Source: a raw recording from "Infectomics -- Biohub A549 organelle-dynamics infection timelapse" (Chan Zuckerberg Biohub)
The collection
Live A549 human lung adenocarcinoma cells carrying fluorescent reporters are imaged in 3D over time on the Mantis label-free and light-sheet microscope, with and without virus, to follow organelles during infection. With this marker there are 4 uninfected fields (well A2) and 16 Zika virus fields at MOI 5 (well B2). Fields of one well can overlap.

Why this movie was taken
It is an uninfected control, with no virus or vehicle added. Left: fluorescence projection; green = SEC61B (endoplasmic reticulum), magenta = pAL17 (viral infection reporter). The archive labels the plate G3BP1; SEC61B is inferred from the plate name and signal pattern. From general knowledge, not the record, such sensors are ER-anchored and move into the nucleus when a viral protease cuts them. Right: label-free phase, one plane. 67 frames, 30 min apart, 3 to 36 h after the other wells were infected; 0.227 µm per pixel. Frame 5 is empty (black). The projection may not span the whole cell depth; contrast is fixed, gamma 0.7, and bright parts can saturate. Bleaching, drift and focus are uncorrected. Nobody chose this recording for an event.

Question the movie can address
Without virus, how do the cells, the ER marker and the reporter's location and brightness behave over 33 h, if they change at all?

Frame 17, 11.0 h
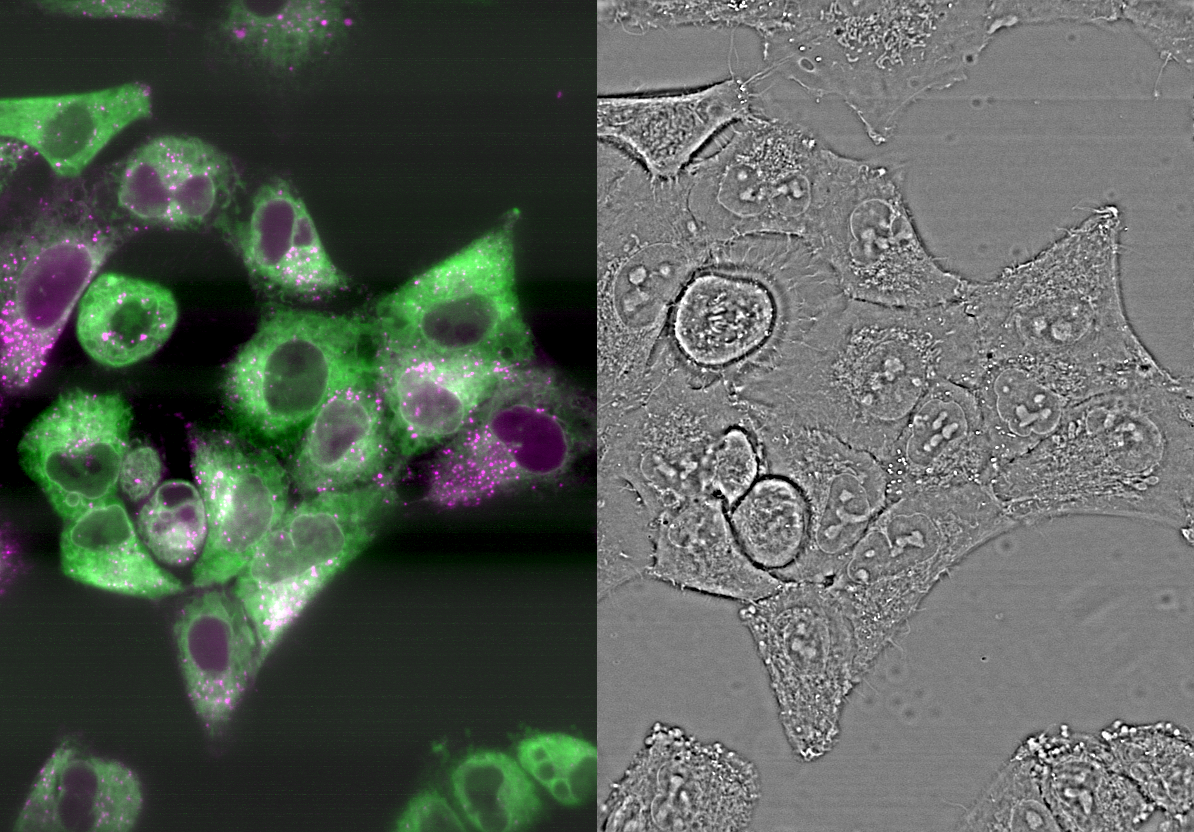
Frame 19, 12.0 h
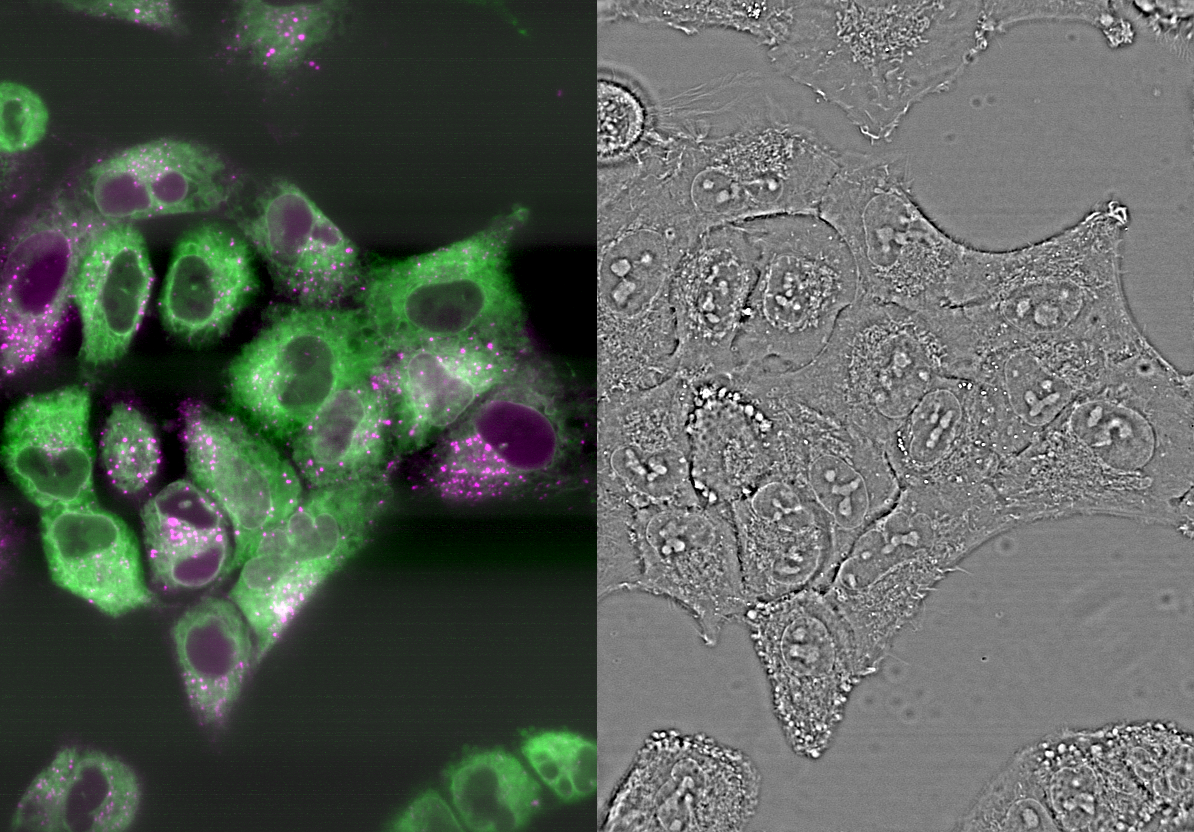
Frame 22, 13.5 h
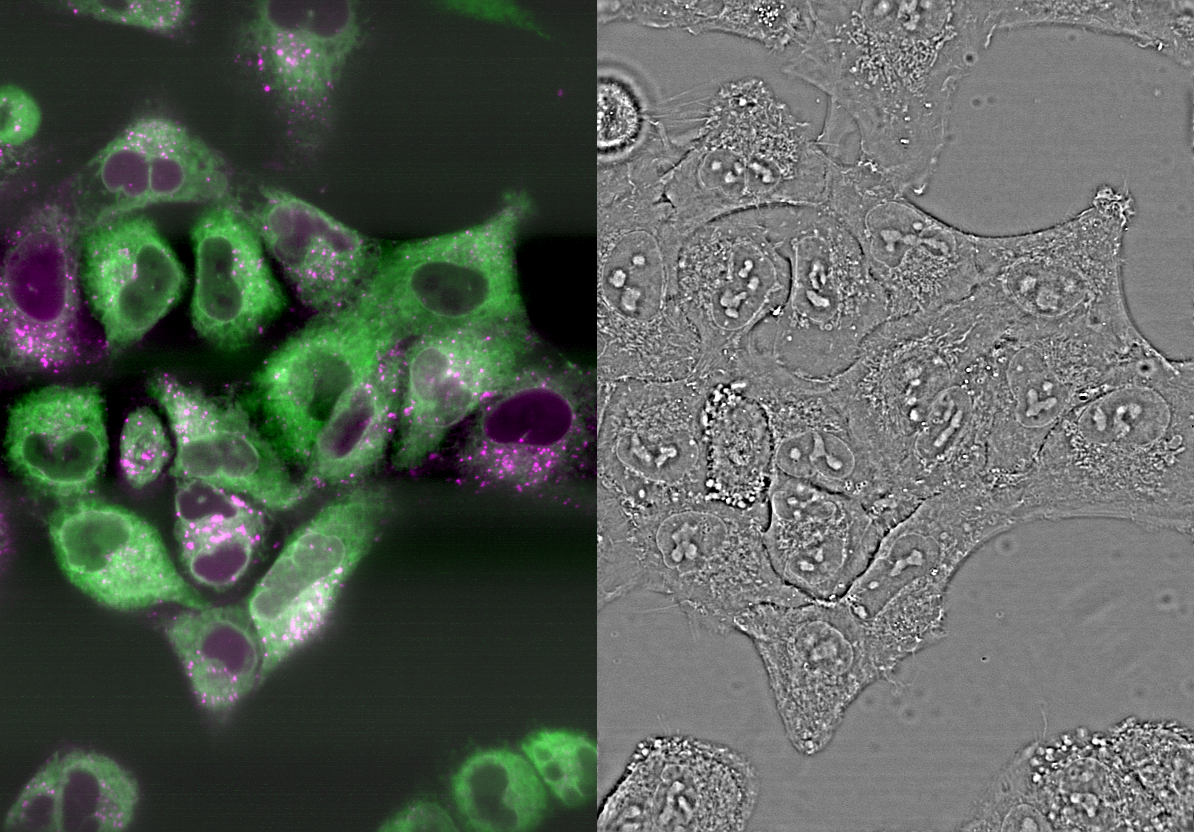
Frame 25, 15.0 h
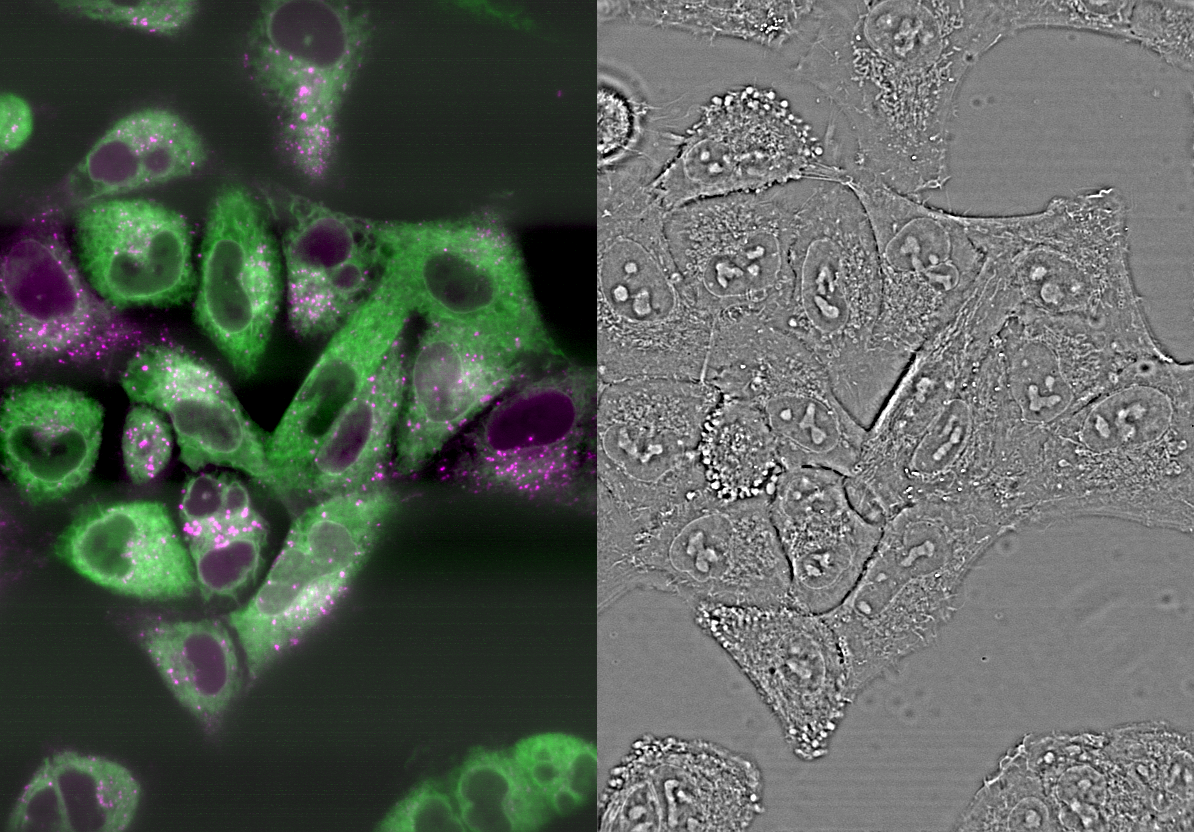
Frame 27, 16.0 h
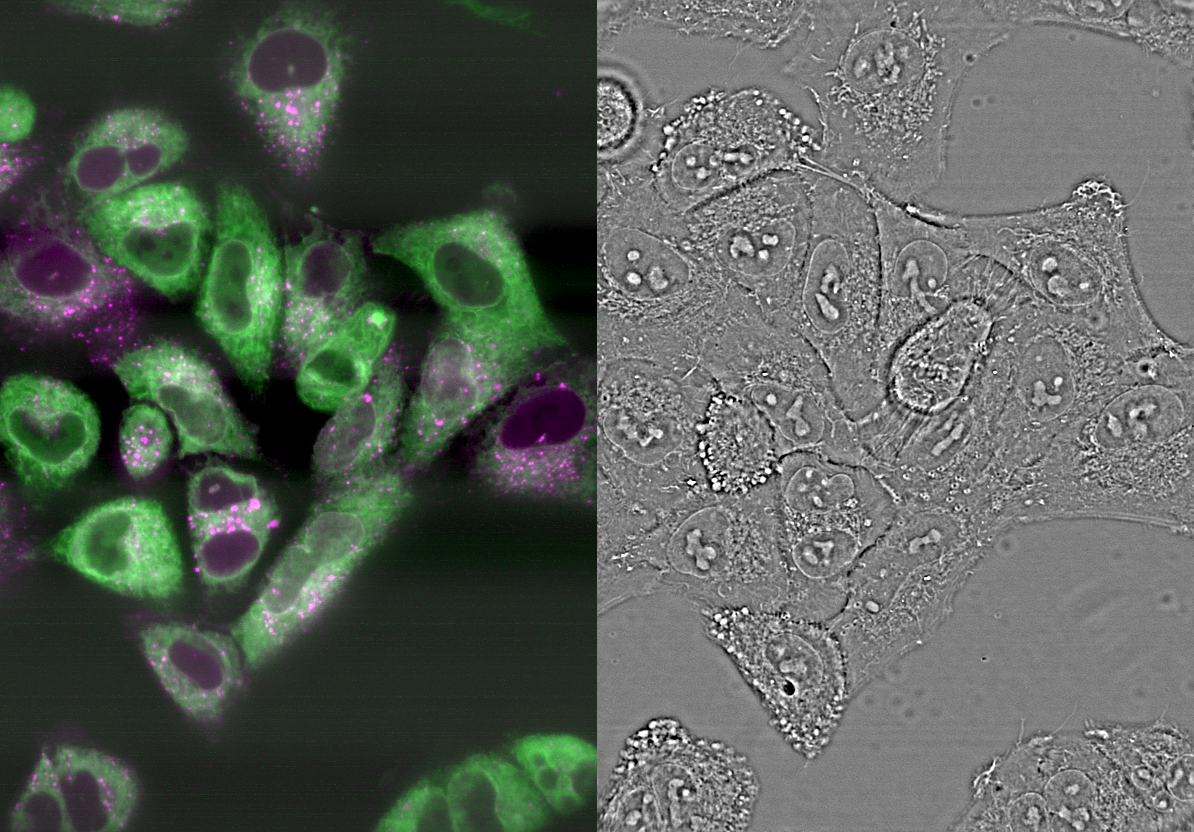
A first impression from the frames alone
Apparently nucleus-free cell body survives about 25 h with ER and reporter puncta. Seen: from 11 to 36 h this body keeps a membrane-bounded shape, SEC61B signal and reporter puncta. It switches between beaded and smooth margins, and no SEC61B-rimmed nucleus is ever clear. Known: enucleated cytoplasts usually decline over one to a few days. Inference: this may be a spontaneous cytoplast living on inherited RNA and protein. Its movements suggest its cortex and adhesions still work.

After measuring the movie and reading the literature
Nucleus-free daughter cells last about a day
In films of untreated lung cancer cells, two faulty divisions each left a cell body with no visible nucleus; one was still intact when filming ended 25 hours later, and the other stayed spread for about 21 hours and then broke down.

First, what could not be tested: these movies carry no DNA, 3D or virtual-nucleus channel and no measure of translation. 'Nucleus-free' means none visible.

An uninfected A549 cell rounds up at 7.5 h and divides badly at about 10-11 h. One product keeps two ER-rimmed nuclei with nucleoli to the end. The other is a small body whose ER at 11 h forms an unbroken reticulum. In 15 of 15 sampled phase frames to 36 h it shows no nuclear outline or nucleolus. A SEC61B void test separates it from its sibling (0.57-0.88 against 0.19-0.29) but not from two other nucleated cells (0.38-1.23), so phase carries the argument.

The first reader's core observation stands, but the edge progresses from smooth to beaded to smooth with granules rather than switching, and a nucleated neighbour beads too. Persisting puncta also hide a loss of diffuse marker: SEC61B falls about four-fold and diffuse pAL17 about ten-fold (half-times 8.6 and 4.6 h), while other cells lose 22% and 14% overall. One nucleated cell nevertheless lost about two thirds of both, so dimming alone is not diagnostic; the falling pAL17/SEC61B ratio is more specific.

A second case occurs in 1 of 4 other movies. In A2_001001 a large mitotic cell splits three ways at 3.5 h; two lobes hold rimmed nuclei and rejoin into a giant multinucleate cell by about 6.5 h, and the third shows none. It stays spread for about 21 h, gains bright ER vesicles, then blebs and shrinks. Its markers fall too (8.9 and 5.1 h over frames 8-36), but SEC61B then stops falling and the whole-period fit is slower (11.9 and 6.8 h). So there are 2 bodies in 5 movies, both in one well; the three-way split is seen in 1 of 2, and late breakdown in 1 of 2.

Could image processing produce this? The projection may hide a nucleus, but not the phase result in the same way; a single phase plane could. Saturation flattens early values, and the display black point clips faint reporter (local background reads zero), so late half-times are approximate. Half-hour gaps hide the main film's lobe at frames 15-16.

Living on inherited RNA and protein remains an inference, as do working cortex and adhesions. Multipolar mitosis and rejoining of daughters are known (PMC13325660; PMC2289843). What is left is two anucleate products followed for about a day.

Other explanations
1. Nucleus hidden by the projection or the single phase plane: about 7%. For: void test overlaps two nucleated neighbours. Against: no nucleolus in 15 of 15 phase frames.
2. Micronucleus or chromatin mass without a nucleolus: about 15-20%; cannot be excluded.
3. Dying fragment: true as the end of 1 of 2, with vesicles from early on; against for the main body, still bounded at 36 h. Viability was not measured.
4. Marker loss by bleaching: unlikely (other cells -22% and -14%). By thinning or dilution: a real contributor, since a nucleated cell dimmed as much in SEC61B; it does not explain the falling pAL17/SEC61B ratio.
5. Open bridge to the sibling: unlikely after about frame 28, when gaps and other cells lie between them; not excluded before.
6. Failed bipolar division with a shed lobe rather than a tripolar one: open for the main movie (about 40%).

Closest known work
Nearest opened: PMC13325660 (keyword passages only), spontaneous multipolar mitosis in cancer cells; it mentions failed cytokinesis and fusion of daughters. Same: the division type and rejoining. Left as new: following the anucleate product and its markers for about a day; 'anucle' gave no match in the passages I saw. 
PMC2289843 (keyword passages only): multipolar cancer mitoses with near-random chromosome distribution; an anucleate product is an expected extreme; no match for one being followed. 
PMC6721694, PMC3382600, PMC9957731: opened by keyword, no match; multipolar or multi-daughter divisions and giant cells. 
PMC3071733 (not opened): fate of multipolar mitoses in lung cancer cells; could well report this. 
PMC7500557 (opened by keyword on survival, no match; abstract) : artificially enucleated cells; its abstract says polarisation and migration may not need the nucleus. PMC12341899 and PMC13419584 (abstract only): enucleated cells; natural anuclear neutrophils.
Survival of enucleated cells for one to a few days is general knowledge, not read here.

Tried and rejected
SEC61B void ratio as sole nucleus detector: rejected, overlaps nucleated cells and reads 0.34-0.75 in the second body. Watershed area over time: unreliable in frames 44-56. Seeing the third lobe at main frames 15-16: ambiguous. Bleaching as sole cause of marker loss: not supported. Marker loss as a feature of anucleate bodies only: rejected, a nucleated cell also dimmed. An initial SEC61B plateau as a shared feature: not shown, the second body is saturated early. Number of abnormal divisions without such a body: not counted; multinucleate cells without a noticed anucleate partner exist in other2, history not traced. Searches 19, 28, 29, 30, 34, 39 found no followed anucleate daughter; not proof of absence.

